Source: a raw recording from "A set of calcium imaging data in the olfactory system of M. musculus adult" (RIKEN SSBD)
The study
Two-photon GCaMP imaging in living adult mice of olfactory sensory neurons and of mitral/tufted cell dendrites in olfactory bulb glomeruli, under controlled nasal airflow and odor presentation. Series vary airflow rate, odor, dilution, and periodic versus continuous airflow.

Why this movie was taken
It is one trial of many, not selected for its content, and may be uneventful. A tracheotomized mouse expressing GCaMP3 (brighter when calcium rises) in mitral/tufted cells (dendrites in glomeruli, inferred) is given limonene 1:100 (dilution inferred from the file name) with artificial sniffing, one cycle per 0.6 s (inferred). The 9 in the name may be a trial number. Both panels show the same 509 x 509 µm field, 1.99 µm per pixel. Left: fluorescence. Right: dF/F against the mean of 48-53 s; black no change, red +30%, yellow +80%, white +150% or more (clipped), blue -25%, cyan -50%. 88 frames, 0.429 s apart, 39.9-77.3 s of an 81 s recording. Odor onset is unrecorded; about 55 s is inferred from other trials. Three-frame running mean, blurred dF/F, no motion or bleaching correction; sniffs are unresolved, and fast flicker or banding may be aliasing.

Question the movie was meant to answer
Does mitral/tufted fluorescence change around limonene presentation and, if so, where, when and in which direction?

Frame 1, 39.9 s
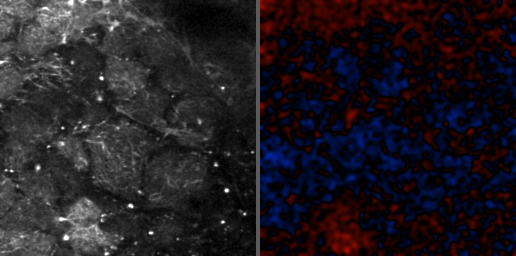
The mitral and tufted cells of the olfactory bulb are the output neurons here, and GCaMP3 reports calcium in their apical dendrites. Each cell typically sends its apical tuft into one glomerulus, where axons of sensory neurons sharing an odorant receptor release glutamate onto it. Juxtaglomerular interneurons shape that input, so calcium can rise with excitation or fall below its resting level when inhibition suppresses ongoing firing. The rounded territories, many about 100 µm across and filled with fine processes, are glomeruli; the dark seams between them are probably unlabelled juxtaglomerular cells and other tissue.

Artificial sniffing should drive air through the nose every 0.6 s, and airflow alone can excite some sensory neurons. Limonene will test which glomeruli gain or lose activity on top of that drive.

At this moment, some 15 s before the inferred odor onset, the tufts are in a baseline state that is not uniform. Calcium signal is modestly higher than in the 48-53 s reference in one brightly labelled glomerular cluster and across a fibre-rich margin, and slightly lower in several other glomeruli. Spontaneous or airflow-driven activity could explain this, as could slow drift, bleaching or tissue movement; the fine mottling is mostly noise. Bright fluorescence by itself reflects expression as well as calcium.

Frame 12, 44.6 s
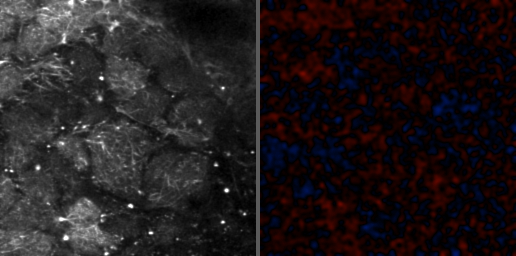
The mitral and tufted tufts are still in their pre-odor baseline, with weak fluctuations and no sustained response. The large central glomeruli, slightly below reference at first, turn weakly positive near 40.8 s, slip back by 41.6 s, and are weakly positive again near 42.5 and 43.8 s before settling near zero. The brightly labelled cluster, about 8% high at first, also rises and falls repeatedly and stands near 4% at 44.6 s.

These reversals weaken the earlier suggestion of slow drift or bleaching. Each artificial sniff probably brings a pulse of receptor-neuron input that briefly raises dendritic calcium; sampled every 0.429 s, a 0.6 s rhythm would alias to about 1.5 s, roughly the spacing seen. Tissue movement is an unlikely source, because fixed bright spots in the same field stay in place to about 0.1 µm.

A small patch between glomeruli brightens around 41.6 to 42.5 s and fades, perhaps spontaneous activity in a few processes. One glomerulus at the field's edge dips below reference several times but also crosses above it, so a weak decrease there after limonene would not by itself show inhibition.

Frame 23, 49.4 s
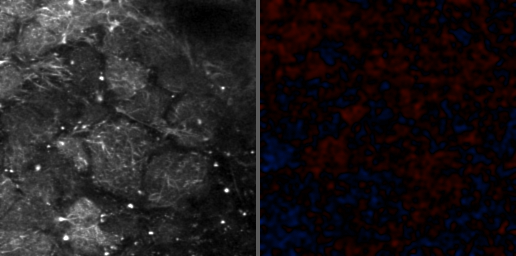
The mitral and tufted tufts remain in their pre-odor baseline, flickering weakly with no sustained response. Around 45.5 s, calcium signal rises slightly in the largest central glomerulus and the brightly labelled cluster, then is gone by 46.3 s. A smaller neighbouring glomerulus is weakly positive near 46.8 s and again at 49.4 s. Each change is only about 3 to 5%, close to the noise, and fits brief spontaneous or airflow-driven input.

A broader pattern also reverses: the upper field is slightly low and the lower field slightly high at 48.5 s, roughly the opposite at 49.4 s. It crosses glomerular borders, as expected if the slow scan samples different rows at different sniff phases. Fixed bright spots hold their position and brightness meanwhile, so the flicker more probably reports sniff-locked calcium than tissue movement.

The glomerulus at the edge is slightly low again at 49.4 s. The last frames fall within the reference period, so their near-zero values are partly built in.

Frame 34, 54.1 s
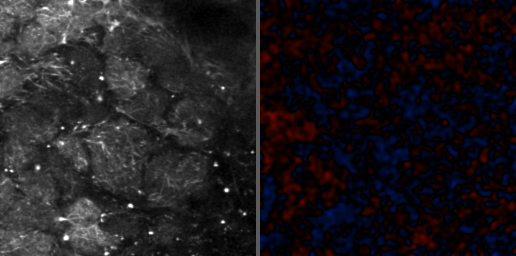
The mitral and tufted tufts have not yet shown a clear odor response; calcium still fluctuates weakly around baseline just before the inferred onset. The brightly labelled cluster is slightly raised at 50.2 s but slightly low by 54.1 s, while much of the upper and central field is about 2% low at 51.9 s. That dip crosses several glomeruli without any shift of the tissue, so a shared sniff phase explains it better than inhibition of one glomerulus.

Two changes are more local. A dim, compact glomerulus-sized territory in the upper field is weakly positive at 53.2 s and no longer stands out at 54.1 s, probably a brief burst of spontaneous or airflow-driven input to the tufts there. At 54.1 s, a dim glomerulus at the field's edge becomes about 4% positive. This could be another such fluctuation or, if limonene arrived early, the first recruitment; persistence would distinguish them. Most of this interval lies within the reference, which mutes slow changes but not these transients.

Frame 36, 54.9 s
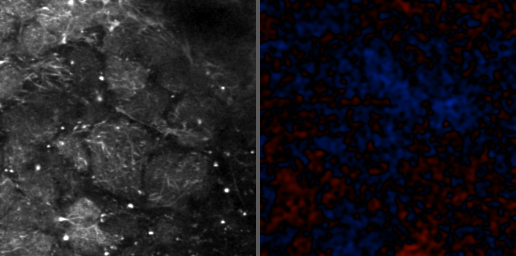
The mitral and tufted tufts are still in their airflow-driven baseline at 54.9 s, and none shows a clear limonene response. The baseline flicker is itself neural activity: it repeats about every 1.5 s, the alias of a 0.6 s sniff, and its phase slides down the scan rows by about two thirds of a cycle, as a 0.6 s rhythm predicts. It is concentrated within the borders of a few glomeruli, namely the brightly labelled cluster, a large upper glomerulus, a sharply bordered central one and the largest central one, while fixed bright spots neither move nor flicker with it. These tufts probably receive receptor neurons that respond to each puff of air; in other mice such drive also differs between glomeruli (PMC13116878).

The upper-central glomeruli, 2 to 6% low at 54.9 s, are therefore probably at a low sniff phase rather than inhibited. The dim edge glomerulus stays weakly positive at 54.5 s but has faded by 54.9 s, which favours a passing fluctuation over recruitment. Frame averaging hides most of the flicker, so its true swing is probably about fivefold larger than the 2% seen.

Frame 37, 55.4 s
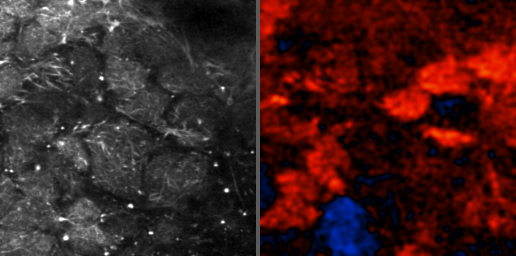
Limonene has now very probably reached the nose: the mitral and tufted tufts switch within one frame from weak flicker to a strong response confined to particular glomeruli. Calcium signal rises about 30% in an upper-central glomerulus, two farther toward the edge and a narrow fibre-rich territory below them, and about 20% in several glomeruli on the opposite side. These probably receive limonene-sensitive receptor axons, whose glutamate depolarizes the tufts. A glomerulus enclosed by the responders stays slightly low, and the largest central ones barely change.

The brightly labelled cluster falls about 11%, up to 15% in parts, with sharp borders. It was one of the glomeruli flickering with each sniff, so limonene may be cutting its airflow-driven receptor input; juxtaglomerular inhibition is the alternative. In other mice, suppressed mitral/tufted calcium was nearly always matched by less glutamate on the same dendrites, which favours lost input (PMC8059884). Opposite changes that respect glomerular borders make movement or drift a poor explanation.

The upper-central dip at 54.9 s now looks like baseline fluctuation rather than early inhibition, because part of it became strongly excited. Three-frame averaging blurs the exact onset.

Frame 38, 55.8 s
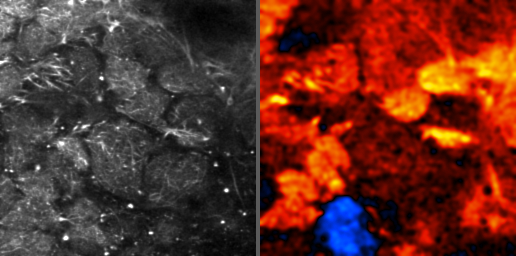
The limonene response is strengthening in both directions. Calcium in the first responding tufts has roughly doubled, to about 60 to 70% above reference in the glomerulus near the edge, its neighbour and the fibre-rich territory below them, and to about 45% in those on the opposite side. The brightly labelled cluster falls further, to about 22% below, nearly 30% in its core, and is visibly dimmer in the raw fluorescence, consistent with deepening loss of tonic input or inhibition. Because a step would become a ramp in the three-frame mean, this growth may be partly smoothing.

More glomeruli reach about 25 to 30%, including one beside the fibre bundles, the sharply bordered central one and a broad upper-central territory, probably through weaker receptor input or lateral excitation. Slender processes at glomerular borders also brighten, probably dendritic shafts carrying depolarization to or from the tufts.

The largest central glomeruli rise only about 10%, and the enclosed one turns weakly positive, so its earlier dip is not sustained inhibition. Part of the upper glomerulus becomes weakly low, a candidate for suppression if it persists.

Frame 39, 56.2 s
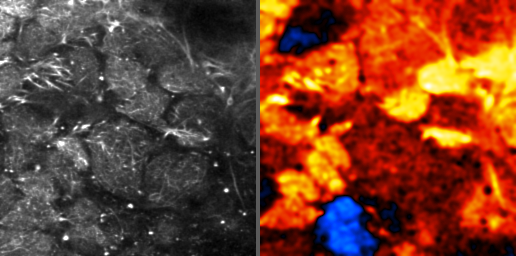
The limonene-responsive mitral and tufted tufts are still being driven harder: calcium signal reaches about 95 to 100% above reference in the glomerulus near the edge, its neighbour and the fibre-rich territory below, and roughly 80% in the upper-central glomerulus. The nearly equal steps since 55.4 s are what three-frame averaging would make of one abrupt rise, so the next frames must show whether calcium is truly still accumulating over successive sniffs.

The glomerulus beside the fibre bundles climbs from about 30 to 55%, perhaps a weaker input. Forked processes meeting the near-edge glomerulus brighten with it, supporting dendritic spread of depolarization.

The brightly labelled cluster levels off near 25% below reference while excitation grows. The low area of the upper glomerulus widens, strengthening the case for a second suppressed site. The sharply bordered glomerulus reaches about 35%, and the largest central and enclosed ones about 15%, so they too are recruited, though weakly. Recruitment is therefore graded across most glomeruli rather than confined to a few.

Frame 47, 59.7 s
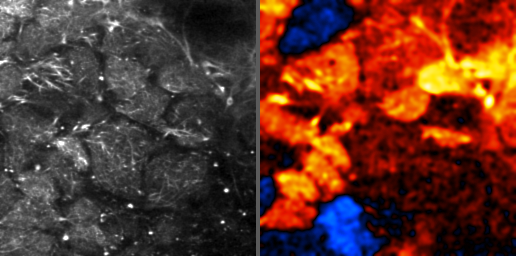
The limonene response peaks near 57.1 s, then excitation relaxes at different rates in different tufts, so calcium did not keep accumulating over successive sniffs. The near-edge glomerulus falls from about 115 to 80% above reference, while the round upper-central one and the fibre-rich territory fall to about 50%. One opposite-side glomerulus barely declines, from about 65 to 58%. The weaker territory at the lower margin and its slender process lose most of their signal by 59.2 s. Receptor adaptation, presynaptic inhibition of receptor axons, or fading odor could contribute; uniform bleaching would not spare one glomerulus.

Suppression persists as excitation wanes. The upper glomerulus becomes low throughout, about 9% on average, confirming a second suppressed site, and the brightly labelled cluster holds near 25% below. A territory beside that cluster also turns weakly low from 58.4 s, perhaps delayed suppression.

A compact body beside the responding glomeruli reaches the 150% display limit by 56.7 s and is still strongly raised at 59.7 s, probably a tufted or other juxtaglomerular cell soma firing with them. The small patch between glomeruli that was active before odor brightens again, to about 35%, near 59.7 s.

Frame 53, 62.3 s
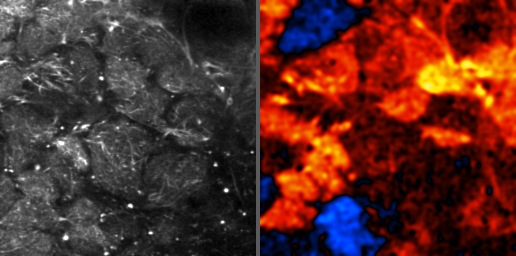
The mitral and tufted tufts are still driven by limonene, but most excited ones are slowly losing calcium. The glomerulus beside the fibre bundles and the round upper-central one slip from about 50% to 35% above reference, mostly by 61.0 s, then nearly level off. The near-edge glomerulus declines from about 80 to 70% and remains among the strongest. Such a plateau suggests continuing input, weakened by adaptation or presynaptic inhibition, rather than leftover indicator signal, which should fall away within a second or so.

Bright fibre segments near the bundles fall alongside their glomerulus, consistent with shafts sharing its drive. The compact soma-like body also drops to about half its peak. The small patch between glomeruli peaks near 60.1 s and is back to about 10% by 61.4 s, a brief burst in a few local processes like those seen before odor.

Suppression does not relax in parallel: the brightly labelled cluster stays about 24% low, and the upper glomerulus is as low or slightly lower. A small edge territory also remains low. Sustained loss of tonic input, or inhibition, therefore does not simply track the excitation of neighbouring tufts.

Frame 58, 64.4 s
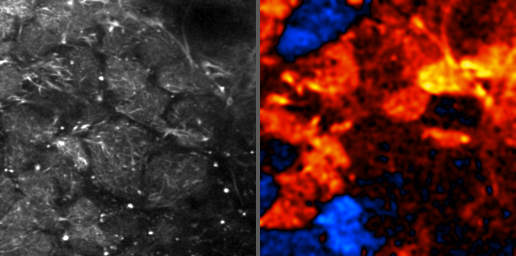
The limonene pattern holds, but one opposite-side glomerulus is losing its excitation much faster than its neighbours. Its calcium falls from about 44 to 26% above reference while the adjoining glomerulus slips only from 47 to 38% and a third from 30 to 27%. Such uneven decline within one odor pulse fits adaptation or presynaptic inhibition specific to that receptor type. The near-edge glomerulus stays strongest, at 60 to 65%.

The suppressed sites are deepening. The upper glomerulus goes from about 11 to 14% below reference, 20% at its core, and the territory beside the brightly labelled cluster from about 3 to 10%, while the cluster itself is steady near 24%. Further loss of airflow-driven input or recruited juxtaglomerular inhibition could do this. The largest central and enclosed glomeruli drift down toward reference but are not clearly below it, so suppression is not spreading generally.

The slender process near the lower margin and its territory brighten slightly again, to about 15 to 18% around 62.3 to 63.5 s, and sink back by 64.4 s. This small fluctuation is not a separate sustained response.

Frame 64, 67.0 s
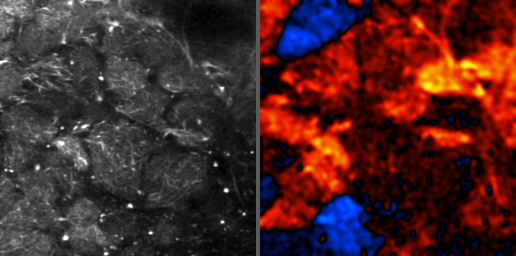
The mitral and tufted tufts are diverging within the limonene response. Calcium in the glomerulus beside the fibre bundles slides from about 32 to 22% above reference, and its bright fibre segments dim with it. One opposite-side glomerulus holds near 40%, whereas its neighbour, once stronger than 60%, has sunk below 20%. The near-edge glomerulus loses only a little, to about 55%. Such uneven decline suggests glomerulus-specific adaptation or presynaptic inhibition of receptor axons more than simple loss of odor, though glomeruli with weaker odor sensitivity could also fade first.

The brightly labelled cluster eases slightly, from about 24 to 20% below reference, while the upper glomerulus stays about 15% low. Through the odor the cluster's sniff-locked flicker has been less than half its pre-odor size, and the upper glomerulus's is also reduced, while the near-edge glomerulus now flickers most strongly. That is what loss of sniff-driven input would do to the suppressed tufts, although inhibition could shunt the same input. The other weakly low patches do not deepen, so steady bleaching does not explain the suppression.

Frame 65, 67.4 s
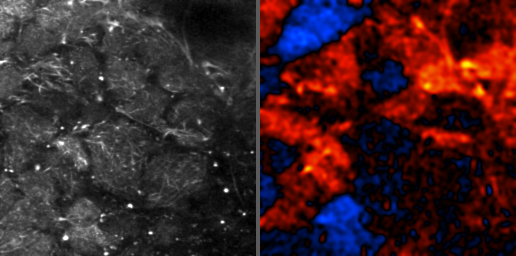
The mitral and tufted tufts lose calcium together within one frame, a faster change than the slow sag of recent seconds. The near-edge glomerulus drops from about 55 to 36% above reference and the stronger opposite-side responder from about 39 to 26%. The sharply bordered glomerulus between the fibre-bundle and near-edge ones, excited at about 12% until now, crosses to about 5% below, 10% in its core. The largest central glomerulus falls from about 7% above reference to near zero.

Falling drive at the end of limonene delivery could do this, and the three-frame mean would show the first part of such a drop early. The losses are several times larger than the sniff-phase flicker of earlier frames, which makes offset the better reading. The sharply bordered glomerulus must be losing more than odor excitation, so local inhibition or lost airflow-driven input probably adds to it.

The fibre-bundle glomerulus barely changes. The brightly labelled cluster rises from about 20 to 15% below reference while the upper glomerulus sinks from 16 to 20%, so the two suppressed sites begin to part company.

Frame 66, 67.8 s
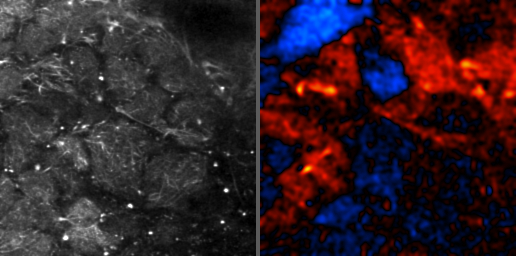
Limonene drive is very probably ending. Excited mitral and tufted tufts keep losing calcium: the near-edge glomerulus falls to about 24% above reference, the opposite-side responders to about 15%, and the fibre-bundle glomerulus now joins them. The persistence of this drop argues against a single sniff-phase dip, although three-frame averaging overlaps these frames.

The brightly labelled cluster moves the other way, its suppression shrinking from about 15% to 7% below reference. Returning airflow-driven input, or release from inhibition, would do this as odor clears.

Other tufts go lower. The sharply bordered glomerulus reaches about 13% below, 20% in its core, the largest central one turns weakly low, and the upper glomerulus sinks to about 26%. They may be undergoing offset inhibition or losing residual drive.

A third group rises at offset. A small territory above the near-edge glomerulus climbs from about 19 to 25% since 67.0 s, and short fibre segments near the bundles brighten while their glomerulus dims. Neighbouring fixed spots neither move nor change brightness, so these are probably separate dendrites becoming active as odor ends.

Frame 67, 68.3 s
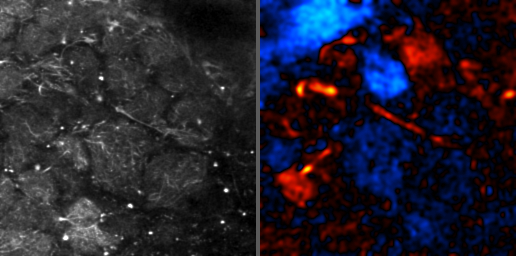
Limonene drive has fallen away from most excited tufts, while a few tufts are excited by its removal. The near-edge glomerulus is within about 5% of reference, and its edge-side neighbour, the upper-central and the fibre-bundle glomeruli are close to baseline too. A small territory just above the near-edge glomerulus, only moderately excited during odor, now stands out at 25%. The opposite-side glomerulus that had faded during odor rises from about 15 to 24% between 67.4 and 68.3 s, while its neighbours keep falling. This is an off response; OFF cells also occur among juxtaglomerular neurons in other mice (PMC3578271), and release from inhibition could produce it.

Suppression separates into two behaviours. The brightly labelled cluster is back at reference, consistent with restored airflow-driven input or release from inhibition. The upper glomerulus instead deepens to about 35% below, 43% in its core, and the sharply bordered one to about 25%. Since the strongly sniff-driven cluster recovers now, a general pause in airflow does not explain their dips; offset inhibition or receptor-specific loss of drive could.

Slender processes stay raised or brighten as nearby tufts fade, probably dendrites of other cells, since the tissue has not shifted.

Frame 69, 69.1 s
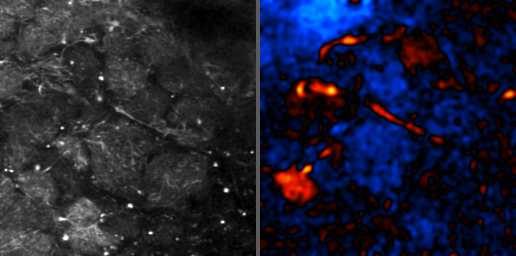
Most mitral and tufted tufts have settled at baseline after limonene, while an off response and an offset suppression run their courses. The opposite-side glomerulus rises further, to about 29% above reference and over 40% in parts, nearly double its level at 67.4 s, and holds there. Its tufts are therefore newly driven after odor ends, not merely slow to decay. The small territory above the near-edge glomerulus falls from about 25 to 11%, and the near-edge glomerulus itself is at reference.

The sharply bordered glomerulus recovers from about 25% below reference to 14% below, and its raw fluorescence visibly brightens. Having dipped for only about two seconds, its tufts probably experienced a short bout of offset inhibition or a pause in airflow-driven input. The upper glomerulus begins to recover too, from about 35 to 26% below, while the largest central one is about 11% low.

An arched process at the border of the upper glomerulus brightens from about 27 to 37%, and segments near the bundles hold at 35 to 45%. Fixed spots beside them keep their position and brightness, so a tissue or focus shift is unlikely; these dendrites are probably active after offset.

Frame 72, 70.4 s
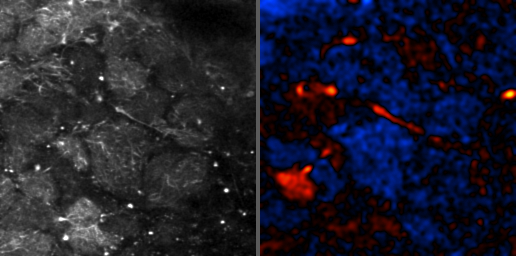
The last strongly suppressed mitral and tufted tufts are now escaping suppression. The upper glomerulus recovers steadily from about 26% below reference to 5% below, and its raw fluorescence brightens with it. It lags the brightly labelled cluster by about two seconds, so airflow-driven input probably returns, or inhibition lifts, on a separate schedule in each glomerulus.

The brightly labelled cluster is 2 to 3% positive at 70.0 and 70.4 s. This is within its sniff-locked flicker before odor, so it is not good evidence of rebound.

The off response of the opposite-side glomerulus is fading, from about 29 to 21% above reference, and the small territory above the near-edge glomerulus falls to about 5%; the near-edge glomerulus itself stays at baseline. The sharply bordered glomerulus recovers to about 7% below and nearly blends into its surroundings, but the largest central one stays about 10% low.

The bright fibre segments and the arched process lose about a third of their signal without moving, while the oblique process holds near 20%, so these dendrites are winding down at different rates.

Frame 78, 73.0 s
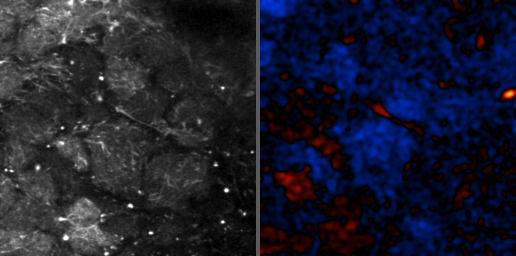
The mitral and tufted tufts are finishing their return to baseline, and the after-responses are draining away. The opposite-side glomerulus falls from about 21 to 8% above reference, and the diffuse signal around the fibre bundles thins to patches. This decline over several seconds, well after the fast offset, fits weakening residual input or a slowly ending off response better than GCaMP3 decay alone.

The slender fibres fade too: the bright segments near the bundles drop from about 20-25% to near 3%, mostly by 72.1 s, while the oblique process beside the largest central glomerulus loses signal more slowly, from about 20 to 8%. Their graded loss in place fits fading dendritic activity or slow calcium clearance.

The brightly labelled cluster flickers between about -2 and +4%, the same range as before odor, so its apparent rebound was ordinary sniff-locked fluctuation. The largest central glomerulus stays about 10% low, joined by the fibre-bundle and upper-central glomeruli. Fixed spots keep their brightness, so bleaching or a focus shift does not explain this; a mild after-depression or reduced tonic drive is more likely.

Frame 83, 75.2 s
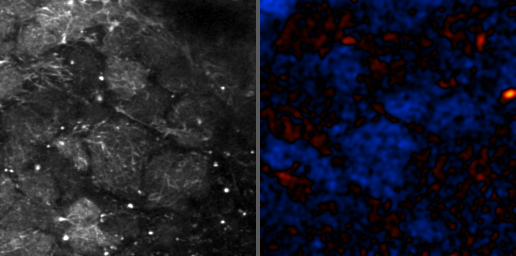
The mitral and tufted tufts are losing the last of the limonene after-response. Calcium signal in the opposite-side glomerulus falls from about 8% to 2% above reference and shrinks to a patch, mostly after 73.9 s. The oblique process beside the largest central glomerulus fades gradually from about 8% to baseline, as expected for waning dendritic activity or slow calcium clearance. Patches in the fibre-bundle territory come and go, so sniff-related fluctuation is now as large as any residual response there.

The brightly labelled cluster shows the same baseline flicker: weakly positive at 73.0 s, near zero by 73.9 s, positive at 74.3 s and gone by 75.2 s, at the aliased sniff spacing. Its airflow-driven rhythm has returned to its pre-odor size.

The largest central, upper-central and fibre-bundle glomeruli stay about 7 to 11% low. A compact spot at the field's edge remains about 50% high while the tufts fade. It first rose with limonene at 55.4 s and never fell back, so it is probably an odor-recruited cell or process with unusually long-lasting activity, not a structure displaced by movement.

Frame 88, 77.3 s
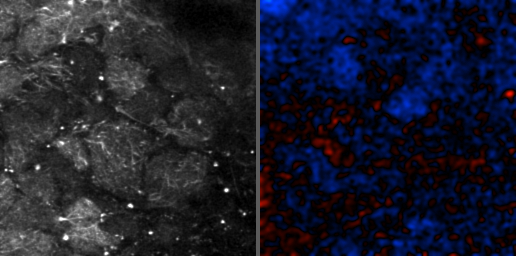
The mitral and tufted tufts are back in a baseline-like state, with only weak fluctuations where limonene had driven large responses. The sniff-locked flicker of the brightly labelled cluster, the upper glomerulus and the sharply bordered one has returned to its pre-odor strength, so the airflow-driven input to these once-suppressed tufts is restored. The cluster is again weakly positive at 76.0 s and near zero by 76.9 s. By 77.3 s the upper field is about 5 to 7% low and the lower field near reference; with no tissue shift to match, a shared sniff phase probably contributes.

The largest central glomerulus, about 9% low until 76.4 s, lifts to about 3% low by 77.3 s, and it flickers with the sniff as strongly as before odor, which argues against lasting loss of drive there. The upper-central glomerulus just above the oblique process and the fibre-bundle one remain about 10% low, a mild after-depression.

A star-shaped patch between glomeruli rises to about 20% at 76.4 s and fades by 77.3 s. It is the same patch that was briefly active before odor and near 60 s, so it probably holds a few local processes that burst spontaneously. The compact edge spot falls from about 45 to 18%, its first clear decline since odor.

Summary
Mitral and tufted cells gather receptor-axon input in glomeruli, where juxtaglomerular interneurons can restrain it; GCaMP3 reports the resulting dendritic calcium. From 39.9 to 54.9 s, a few glomeruli flickered weakly with each artificial sniff, seen as an alias of about 1.5 s; fixed spots did not move with it. At 55.4 s, selected glomeruli became excited while the brightly labelled cluster began to fall. Excitation peaked near 57.1 s, at about 115% in the near-edge glomerulus, then declined unevenly, probably through adaptation or presynaptic inhibition under continuing input. The cluster held near 25% below reference and lost over half of its flicker; the upper glomerulus was suppressed more slowly. From 67.4 s, excitation dropped, probably at odor offset. The cluster recovered by 68.3 s, the upper glomerulus deepened to about 35% below, a sharply bordered one dipped to 25% below, and one opposite-side glomerulus rose again as an off response. Suppression had largely lifted by 70.4 s, and the after-responses had faded by about 75 s, leaving sniff-locked flicker and a few glomeruli about 10% low.

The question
Yes: fluorescence changes around limonene presentation, in both directions and by glomerulus. The frame at 55.4 s shows increases in upper-central, near-edge and opposite-side glomeruli and a decrease in the brightly labelled cluster. At 64.4 s excitation persists and the upper glomerulus is also low. At 68.3 s most excitation has faded, suppression is strong in the upper and sharply bordered glomeruli, and one opposite-side glomerulus is rising. The frames at 39.9 and 77.3 s show much weaker patterns. The movie answers where and in which direction clearly, but when only partly, because odor timing is unrecorded and frames are averaged. One trial cannot prove limonene specificity or identify the inhibitory mechanism.

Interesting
1. The two most suppressed glomeruli are among those that flicker most with the sniff before odor, and their flicker shrinks during limonene and returns afterward. Limonene may therefore silence airflow-driven receptor input, as fits work in which suppressed mitral/tufted calcium was matched by less glutamate (PMC8059884). I am confident of the match, less of the cause, since inhibition could act on the same input. Imaging receptor axons in the same glomeruli, with local GABA-receptor block, would test it.

2. One opposite-side glomerulus, excited above 60% at first, faded to about 15% by 67.4 s, then climbed to about 29% by 68.7 s and held for about a second before fading. A small territory above the near-edge glomerulus and several slender processes also rose as odor ended. This is clear in the signal and not movement; release from inhibition is a guess. Varying odor duration and adding clean-air valve switches would show whether it follows offset.

3. The sharply bordered glomerulus was excited to about 40%, then fell to about 25% below reference for about two seconds at offset. The sniff-driven cluster was recovering at that moment, so a general airflow pause does not explain it. Offset inhibition is possible but untested; faster imaging with recorded valve times would help.

